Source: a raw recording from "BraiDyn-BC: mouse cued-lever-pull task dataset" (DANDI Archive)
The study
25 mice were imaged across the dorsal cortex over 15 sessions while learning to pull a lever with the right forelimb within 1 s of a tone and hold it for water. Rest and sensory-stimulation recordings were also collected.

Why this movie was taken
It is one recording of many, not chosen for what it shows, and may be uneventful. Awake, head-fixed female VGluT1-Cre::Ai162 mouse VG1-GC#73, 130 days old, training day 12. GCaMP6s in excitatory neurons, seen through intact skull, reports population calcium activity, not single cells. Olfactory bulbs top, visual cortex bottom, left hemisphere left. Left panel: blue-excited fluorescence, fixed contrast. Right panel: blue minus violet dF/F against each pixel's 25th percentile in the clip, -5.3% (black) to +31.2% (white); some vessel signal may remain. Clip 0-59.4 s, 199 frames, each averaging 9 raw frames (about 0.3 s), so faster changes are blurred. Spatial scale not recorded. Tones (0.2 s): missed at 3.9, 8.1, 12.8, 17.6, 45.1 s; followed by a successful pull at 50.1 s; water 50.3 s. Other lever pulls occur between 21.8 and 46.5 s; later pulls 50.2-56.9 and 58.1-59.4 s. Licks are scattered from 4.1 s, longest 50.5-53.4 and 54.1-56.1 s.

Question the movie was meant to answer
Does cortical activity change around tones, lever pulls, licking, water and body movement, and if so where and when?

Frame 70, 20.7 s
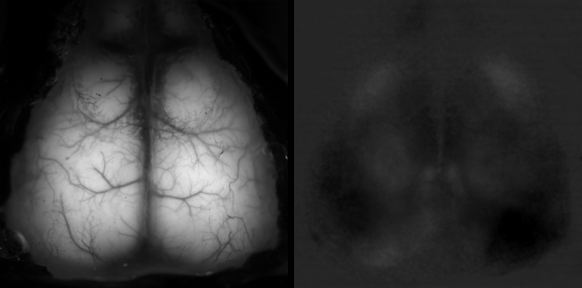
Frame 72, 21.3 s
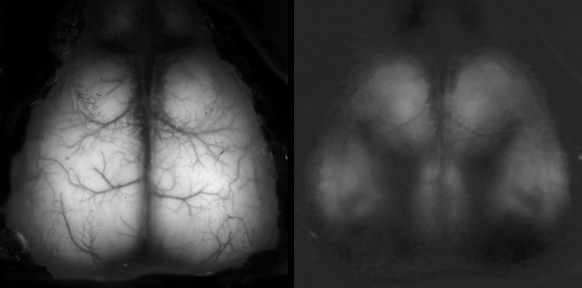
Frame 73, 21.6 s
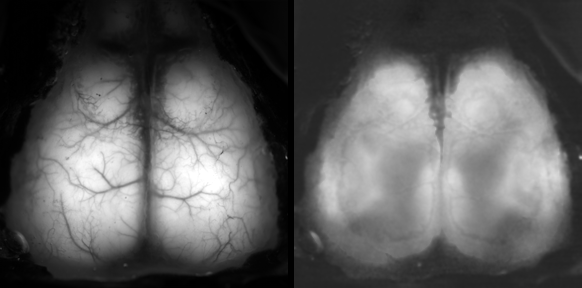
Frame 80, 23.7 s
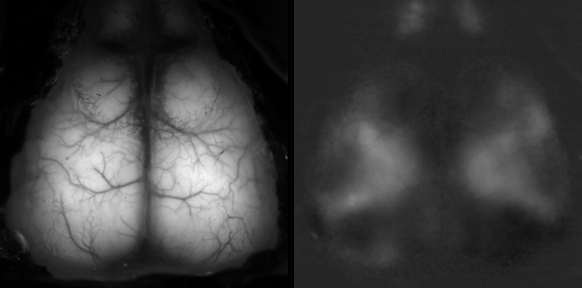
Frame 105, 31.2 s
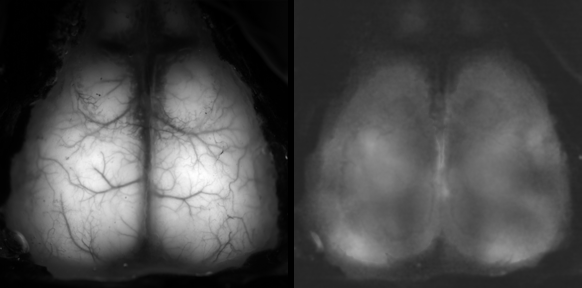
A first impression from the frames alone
Tones may be gated by the mouse's own pulls, placing them at the phase when the next burst is due. From the listed times, no tone sounds between 17.6 and 45.1 s, the stretch in which self-initiated pulls recur. Gaps from the end of one pull to the next are about 2.4-3.5 s there, where both times are listed. The two later tones come 4.0 s after the 41.1 s pull end and 3.6 s after the 46.5 s pull end. A timer reset by each pull would explain this. Because bursts recur every few seconds, such a rule would select moments when a new build-up is likely. Pre-tone activity could then look like anticipation without any expectation of sound, and tone-locked averages would be biased. The gating rule is inferred and is not stated in the background.

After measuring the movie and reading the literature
The mouse's own lever pulls delay the tone
In all 17 cases where a lever pull was the last event before a tone, the tone waited 3.3-4.0 s after the lever was let go, as the dataset's authors describe, and cortical activity before such tones was on average low and flat rather than building up.

The finding asks whether a mouse's own lever pulls decide when the next tone may sound, and whether that puts tones where cortical activity is about to build up. The first part holds; the second does not hold in general.

In the main movie no tone sounds from 17.6 to 45.1 s while the mouse pulls eight times; the next two tones follow release by 4.0 and 3.6 s. Across six movies from four mice, 17 of 17 tones whose last preceding event was a pull come 3.3-4.0 s after release, even after pulls lasting seconds. Without each clip's first tone, fixed by how clips were cut, 13 of 13 remain in that range and none of 5,000 shifted timelines match. Two details stay loose. The shortest lag is longer than a plain 3-4 s draw from the listed release would give (P=0.0075), and resetting is separated from adding by one firm interval once closely spaced pulls are merged.

This is task design and is published: the Methods say a pull in the interval extends it by another 3-4 s, and the Fig. 3 caption repeats it. A related bimanual task counts the same kind of delay from lever return (PMC12370711). Task code and full sessions were not available.

What of the cortex? Before pull-gated tones, activity is low (-0.63 z, P=0.002) and flat, with 8 of 17 rising, or 5 of 13 without first tones. Front, middle and back thirds and the uncorrected fluorescence each also give 5 of 13, while the same measure catches the step at pull onset in 64 of 80 cases. A low level is what a rule demanding three quiet seconds should produce; that cause is inferred. Bursts are only loosely rhythmic.

Some measurements lean the reader's way. All six tones in this movie follow a rise (P=0.049), though four followed missed tones. Gated tones are flatter than a broad control that is declining, while a closer lag-matched control with ten tones points the opposite way. So a small build-up is not excluded. Tones after missed tones show a borderline rise, 11 of 15, carried by two of four movies; licks shortly before two of them in this movie mean that self-timed attempts and expectation cannot be separated.

The residue is a caution: cue timing here depends on recent behaviour, so cue-aligned averages should be conditioned on time since release. It follows from the published rule, so interest is low.

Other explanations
1. Tones independent of pulls: under 1%. 0 of 5,000 shifts match.
2. The mouse suppressing pulls until the tone, as sole cause: under 5%. It does not explain the 27.5 s tone-free stretch or the 4.0 s ceiling; it may add to the pattern, untested.
3. Additive extension per pull: about 10%. 6 of 13 intervals violate it unmerged, 1 of 12 after merging close pulls; the paper's word 'extended' fits either.
4. Clock from pull onset: under 3%. Onset lags reach 5.7 s after long pulls.
5. True anticipation before tones that follow a missed tone (no pull reset): cannot tell. Slope 0.48 z, 11 of 15 rising, P=0.051-0.058; middle third P=0.047, back third P=0.040, uncorrected for several tests. Mean slopes by movie: main 1.04, other2 1.14, other5 -0.39, other6 -0.16, so 2 of 4 movies carry it. In the main movie licks at 12.3 and 16.6 s precede tones at 12.8 and 17.6 s, so self-timed licking attempts explain it equally well.
6. Imaging artefact: cannot create the timing rule, which comes from logged events.

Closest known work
Nearest: PMC12307678 (opened): same dataset, same rule. Left as new: only that lags run from release in 17 of 17 tones and that pre-tone activity is low; both small.
PMC12370711 (opened, passages): cued bimanual lever task; pulls outside the window impose a further 2.5-3.5 s after the levers return. Same delay-from-release rule, different task and interval; no cortical test in the passages read.
PMC8324299 (opened, passages): wheel task with wide-field imaging; trials start after 0.3-0.7 s without wheel movement. Same principle, shorter period.
PMC9671502 (opened, passages): self-paced pulls with a 3 s lockout and wide-field imaging; multi-second activity precedes pulls, with a 15 s no-pull control. No tone.
PMC13738511 and PMC13746218 (opened, abstract only): resting rotational phase at a 'randomly timed cue' predicts whether the mouse pulls, in mouse cortex-wide calcium imaging. Whether this dataset was used could not be seen.

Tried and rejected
Lags from pull onset (spread to 5.7 s). Additive rule (first looked rejected by 6 of 13 intervals; only 1 of 12 survives merging close pulls). Pre-tone build-up in the whole cortex, three regional thirds and raw fluorescence (flat, 5 of 13 each). Strict burst periodicity.
Could processing produce the result? Timing: no; it uses logged events, but clip cutting fixes the first tone, so results are also given without it, and times are rounded to 0.1 s. Cortex: each frame averages 9 raw frames (0.3 s), so only frames wholly before the tone frame were used and faster ramps are blurred. The uncorrected left panel gives the same result (-0.50 z, slope -0.04), so blood-flow subtraction and the 25th-percentile baseline do not create it. Thirds are coarse: before the 50.1 s tone frontal and posterior areas rise while somatosensory cortex is dark (frames 166-168), so a smaller local build-up could be missed. Shift tests treat tones in six clips from four mice; three clips are one mouse and other5 supplies 5 of 13 gated tones.

